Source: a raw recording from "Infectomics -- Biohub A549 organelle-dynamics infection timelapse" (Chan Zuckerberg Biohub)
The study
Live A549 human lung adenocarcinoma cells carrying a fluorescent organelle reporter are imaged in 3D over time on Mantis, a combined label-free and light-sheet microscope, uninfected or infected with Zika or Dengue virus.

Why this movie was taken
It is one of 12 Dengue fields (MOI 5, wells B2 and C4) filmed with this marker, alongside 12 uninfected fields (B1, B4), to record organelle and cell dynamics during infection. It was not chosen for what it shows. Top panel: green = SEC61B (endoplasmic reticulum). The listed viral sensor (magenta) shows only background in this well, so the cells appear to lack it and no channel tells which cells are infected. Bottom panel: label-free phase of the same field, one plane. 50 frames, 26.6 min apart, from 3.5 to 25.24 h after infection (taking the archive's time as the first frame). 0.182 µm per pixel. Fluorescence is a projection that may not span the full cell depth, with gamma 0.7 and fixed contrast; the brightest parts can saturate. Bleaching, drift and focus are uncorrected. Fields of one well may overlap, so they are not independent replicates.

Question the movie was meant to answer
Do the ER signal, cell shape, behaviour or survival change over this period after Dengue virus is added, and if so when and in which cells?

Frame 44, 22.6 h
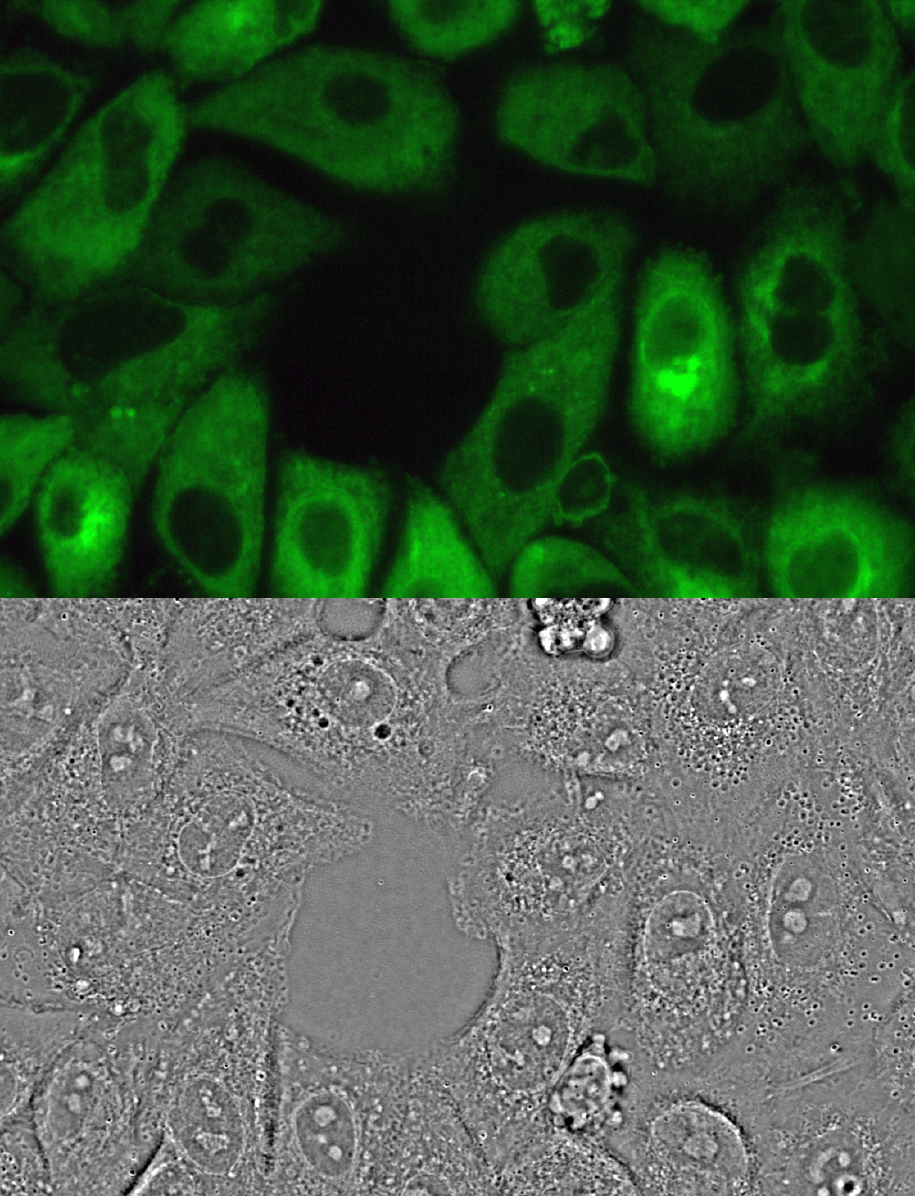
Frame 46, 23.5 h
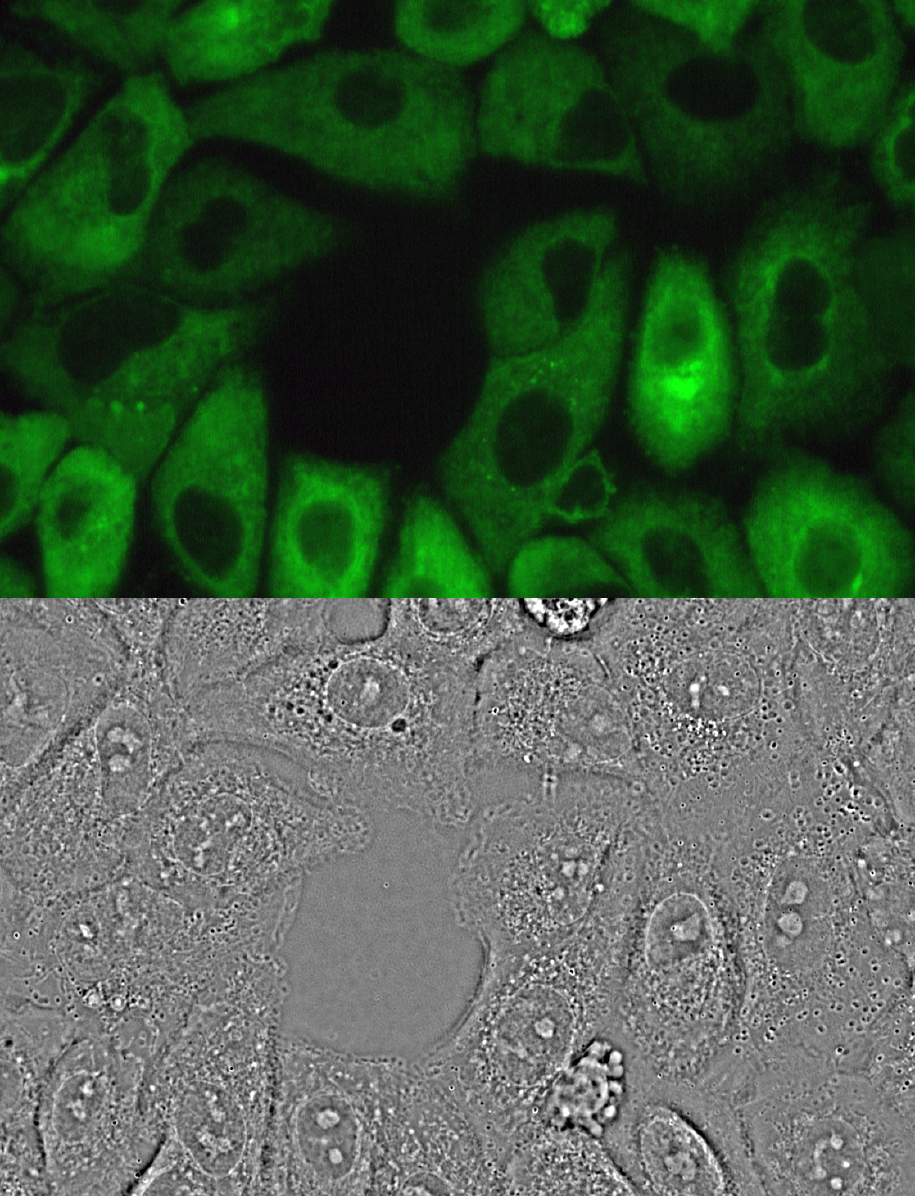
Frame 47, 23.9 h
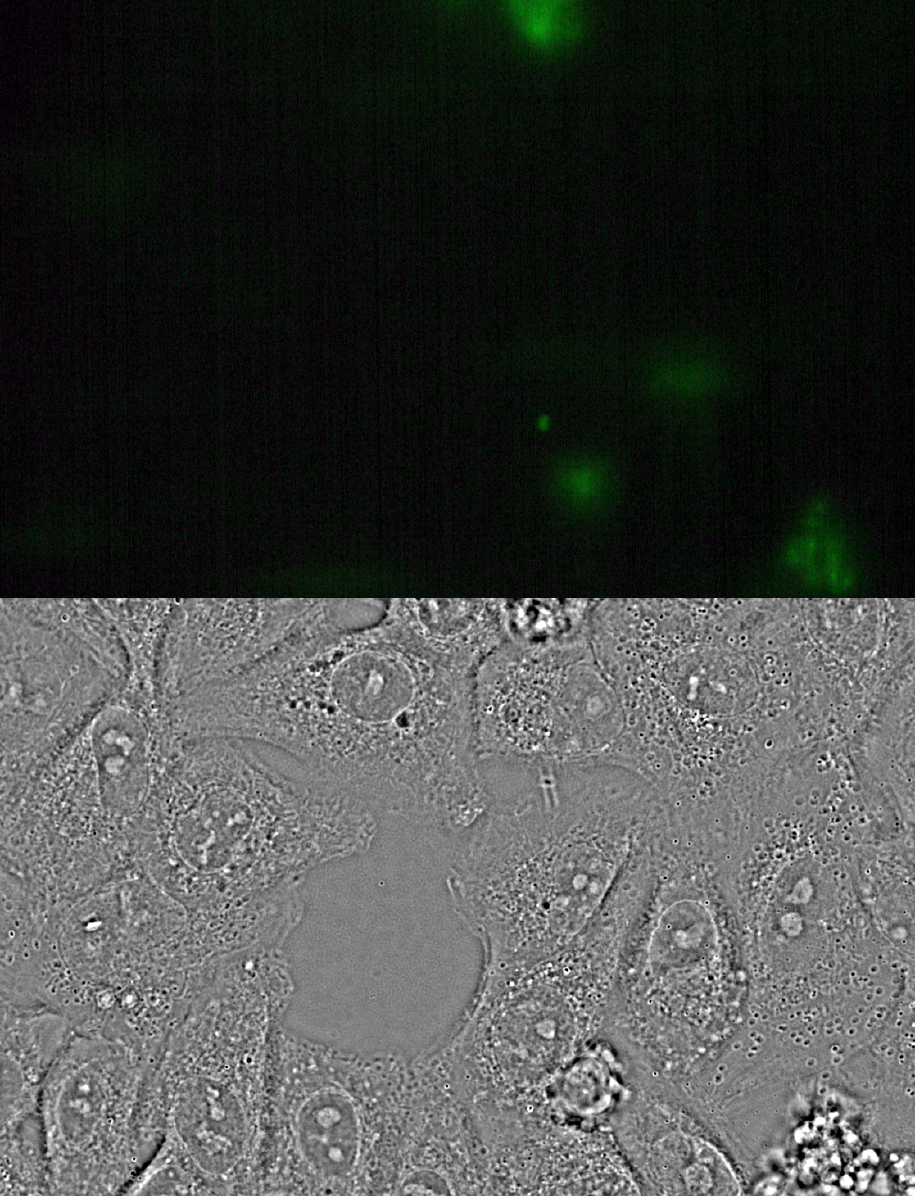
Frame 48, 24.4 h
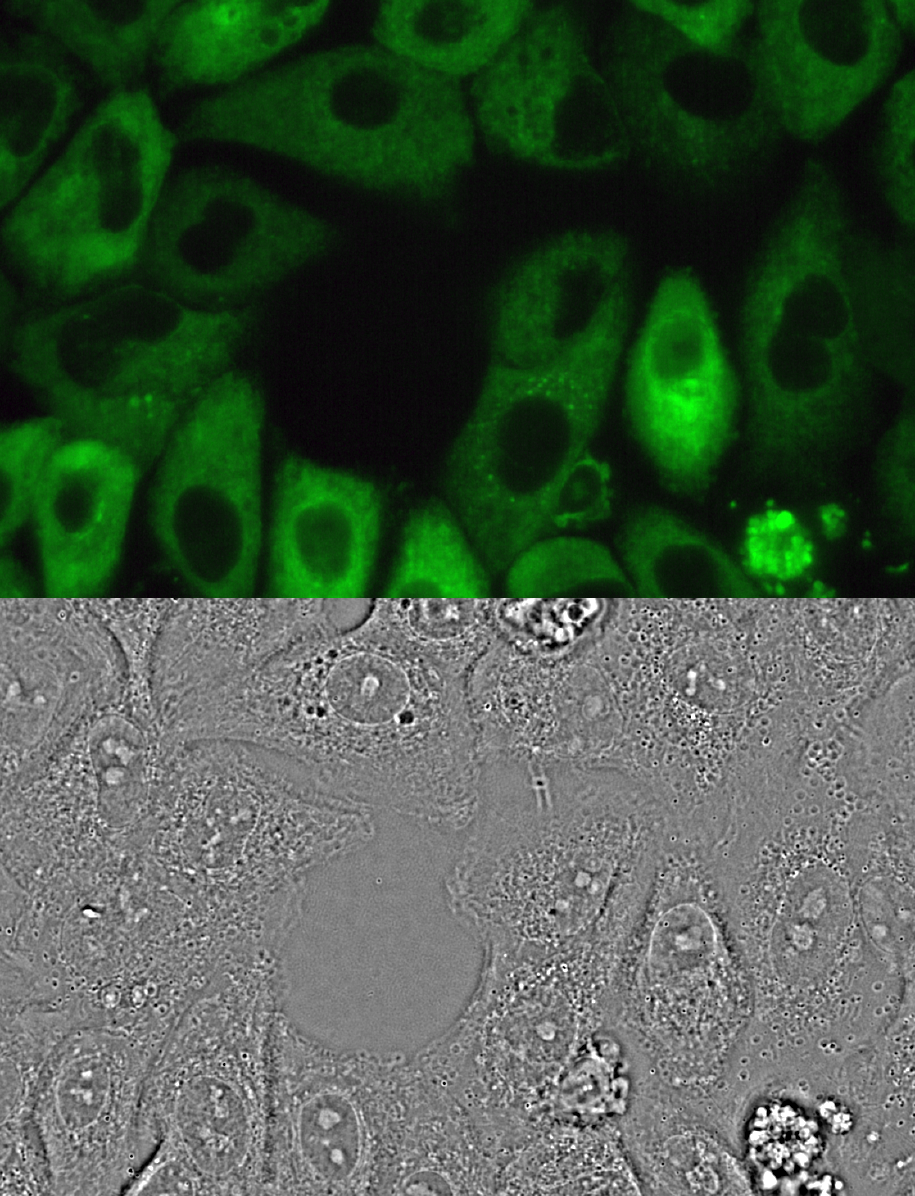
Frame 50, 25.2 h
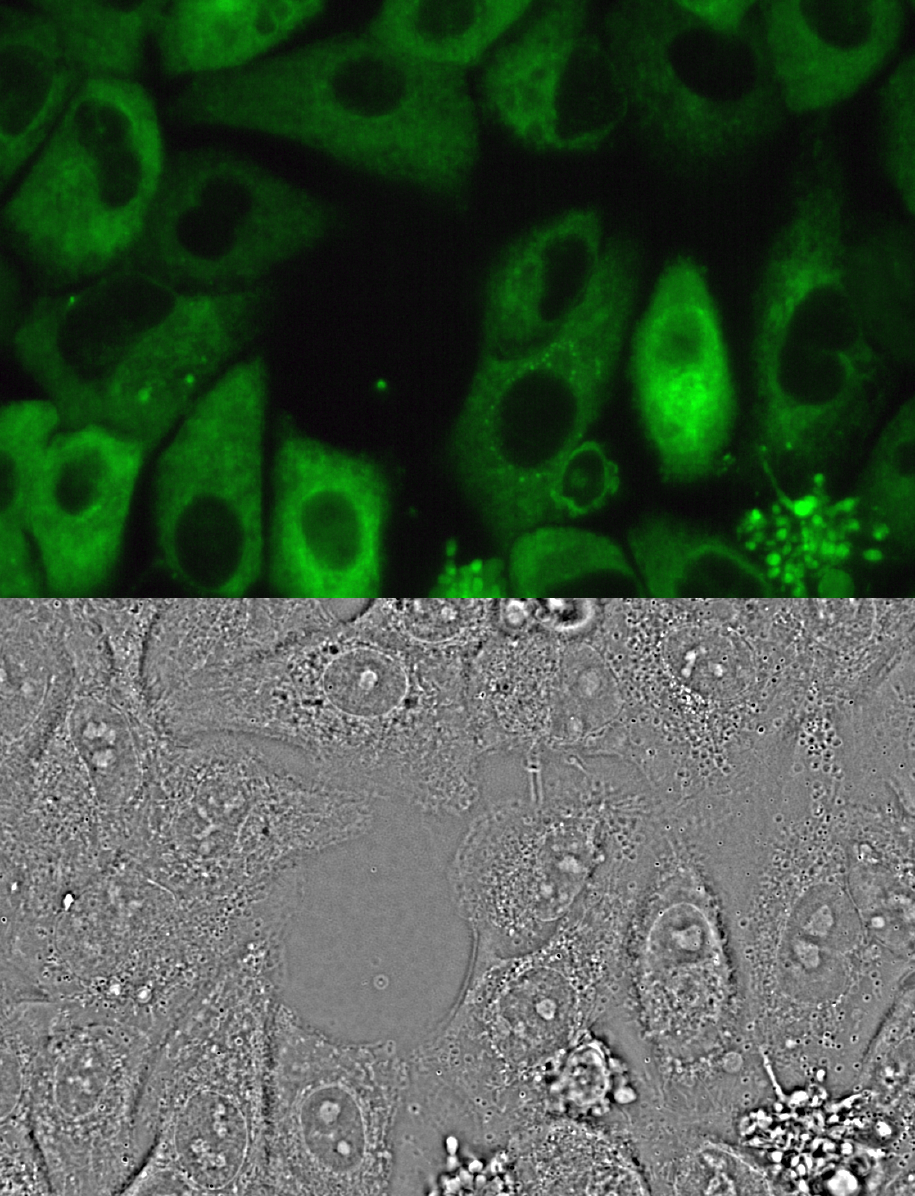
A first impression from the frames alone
SEC61B-bright puncta accumulate late in an otherwise evenly filled ER. Seen: this cell's ER is smooth for most of the movie. From about 21.2 h small discrete SEC61B dots appear between nucleus and upper end, and they look more numerous by 24.4-25.2 h, on both sides of a focus failure and while overall signal falls. The notes do not mention them. Established: ER can be delivered to lysosomes by ER-phagy, Dengue can interact with autophagy and ER-phagy, and overexpressed membrane proteins can form whorls. Inference: the dots could be ER-phagy or lysosomal reporter, ER whorls, viral membrane packets, or ER-containing debris taken up from the adjacent bleb cluster. They begin just as this cell is stretched by its neighbour's division. A better focal plane or fading background could also reveal dots already there.

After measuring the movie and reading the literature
Bright ER-marker dots build up in one cell
In the last hours of one dengue-exposed movie, 1 measured living cell gathers small dots bright in an ER marker around its nucleus; what the dots are was not tested, and by eye 1 uninfected cell shows a similar cluster, so nothing here ties them to the virus.

The tests that would name these dots (lysosome marker, bafilomycin, autofluorescence, raw z-stacks, infection marker) cannot be run here. What follows is one cell in one movie.

A living cell at the gap edge has an evenly filled ER for most of the movie, then gathers small SEC61B-bright dots around its nucleus. With the nucleus tracked and the bleb cluster left out, spots more than 30% above local ER number mostly 0-2 per frame to frame 38, 7-9 in frames 41-46 and 16-18 in frames 48-50; dark control spots stay at 0-2 from frame 39. Faint dots at frames 38-40 precede the neighbour's rounded-up stage, so its division is not a convincing trigger.

Fading alone does not explain the late rise: from frame 38 to 48 absolute excess doubles while the ER dims, then eases slightly. Two cautions remain. The count doubles across the focus failure at frame 47, so the last step may include refocusing, and the projection may not span the cell. Faint dots planted in bright early frames are not recovered, so earlier absence is not shown.

Dots lie on or near phase-dense perinuclear granules more than controls do (+20.0 against -0.5), but these are repeats from one cell, controls were not matched for side, and the peak is offset by some pixels. This fits lysosome-related bodies receiving ER membrane without proving it. Acid quenches GFP in lysosomes and the record names no tag, so autofluorescent granules remain a serious rival. Bleb uptake is unlikely here, since contact existed from the start without dots.

Dengue is not implicated. By eye, dotted cells occur in 2 of 2 other dengue movies and 1 of 3 uninfected movies, unblinded. Measured, the C4 cell already scored high at frame 1 and the uninfected cell rose only weakly. Three automated comparisons show no dengue excess, though they are too crude to exclude a modest one. Infection of the focal cell is unknown, and dengue/Zika protease is reported to suppress FAM134B ER-phagy.

No source paper was found. The nearest live dengue ER study, in the passages read, reports perinuclear brightening, not dots; ER proteins reaching lysosomes as puncta are known. What is new is only the timed appearance in this cell. The most economical reading is ordinary turnover of an expressed ER membrane protein.

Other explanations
1. Autofluorescent lysosomal/lipofuscin-like granules with no SEC61B: about 15%. For: on or near dense granules, no quenching problem. Against: nothing direct; not tested.
2. Reporter aggregates or ER whorls: about 12%. For: expressed membrane protein. Against: association with dense granules, itself only loose.
3. Focus or projection (dots present earlier but outside the projected depth, or too faint): about 10%. For: projection may not span the cell; count doubles across the frame-47 focus failure; faint early dots undetectable. Against: the rise from 0-2 to 7-9 comes before frame 47; absolute excess rises from frame 41.
4. Dengue-specific effect (viral membrane packets or virus-driven ER-phagy): about 8%. For: by eye more dotted cells in dengue fields. Against: 1 uninfected cell by eye; late isolated bright minus dark spots per 1e5 px are 11.5, 12.3, 17.8 (dengue) and 8.2, 12.2, 9.4 (uninfected); late mean net spots per nucleus 2.33, 3.11, 3.87 (dengue) and 3.04, 4.01, 2.05 (uninfected); infection of the cell unknown; dengue/Zika protease is reported to suppress FAM134B ER-phagy.
5. Debris from the adjacent bleb cluster: about 5% for the focal cell. Against: in contact from the start without dots, which ring the nucleus instead. More plausible for the large bodies in the left-edge cell.

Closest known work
Nearest by system: PMC9640912 (passages opened): live single-cell ER imaging in dengue with a protease-activated reporter; same virus and time scale; reports rising perinuclear ER intensity in infected, not mock, cells; the passages read report no ER dots.
Nearest by process: PMC11864615 (passages opened): SEC62-Halo-GFP reaching LAMP1-positive bodies appears as Halo-only puncta because GFP is quenched; marker-proven, different reporter, no virus.
PMC13392929 (passages opened): review of dengue/Zika protease cutting FAM134B and suppressing ER-phagy (citing Lennemann and Coyne 2017, not opened); predicts fewer such dots in infected cells.
PMC7744050 (passages opened): constitutive ER-phagy of excess membrane proteins in yeast.
PMC10136497 (abstract only): ER-phagy flux indicator.
Left as new: only the timed appearance of SEC61B dots in one A549 cell; no new mechanism.

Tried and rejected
Early detectors excluded perinuclear dots or granular regions and missed visible spots; discarded.
Three dengue/uninfected comparisons found no dengue excess. A check: late bright/dark spots per 1e4 px 1.07/0.70, 1.35/0.56, 1.14/0.23 (dengue), 2.11/1.56, 1.67/0.78, 1.27/0.99 (uninfected). A check: late fraction of nuclei with 8 or more net spots 0.09, 0.03, 0.15 (dengue), 0.12, 0.17, 0.05 (uninfected). A check: given under rivals. All are weak negatives: they also pick ER texture and edges, and miss clustered dots.
Single cells: in the C4 cell top-ten contrast goes 0.32 (frame 29) to 0.51 (frame 50), but is also 0.51, with 15 spots, at frame 1. In the uninfected cell 1-3 spots in frames 21-31 and 1-8 in frames 35-49; its tracker jumped between two nuclei and partly missed the cluster.

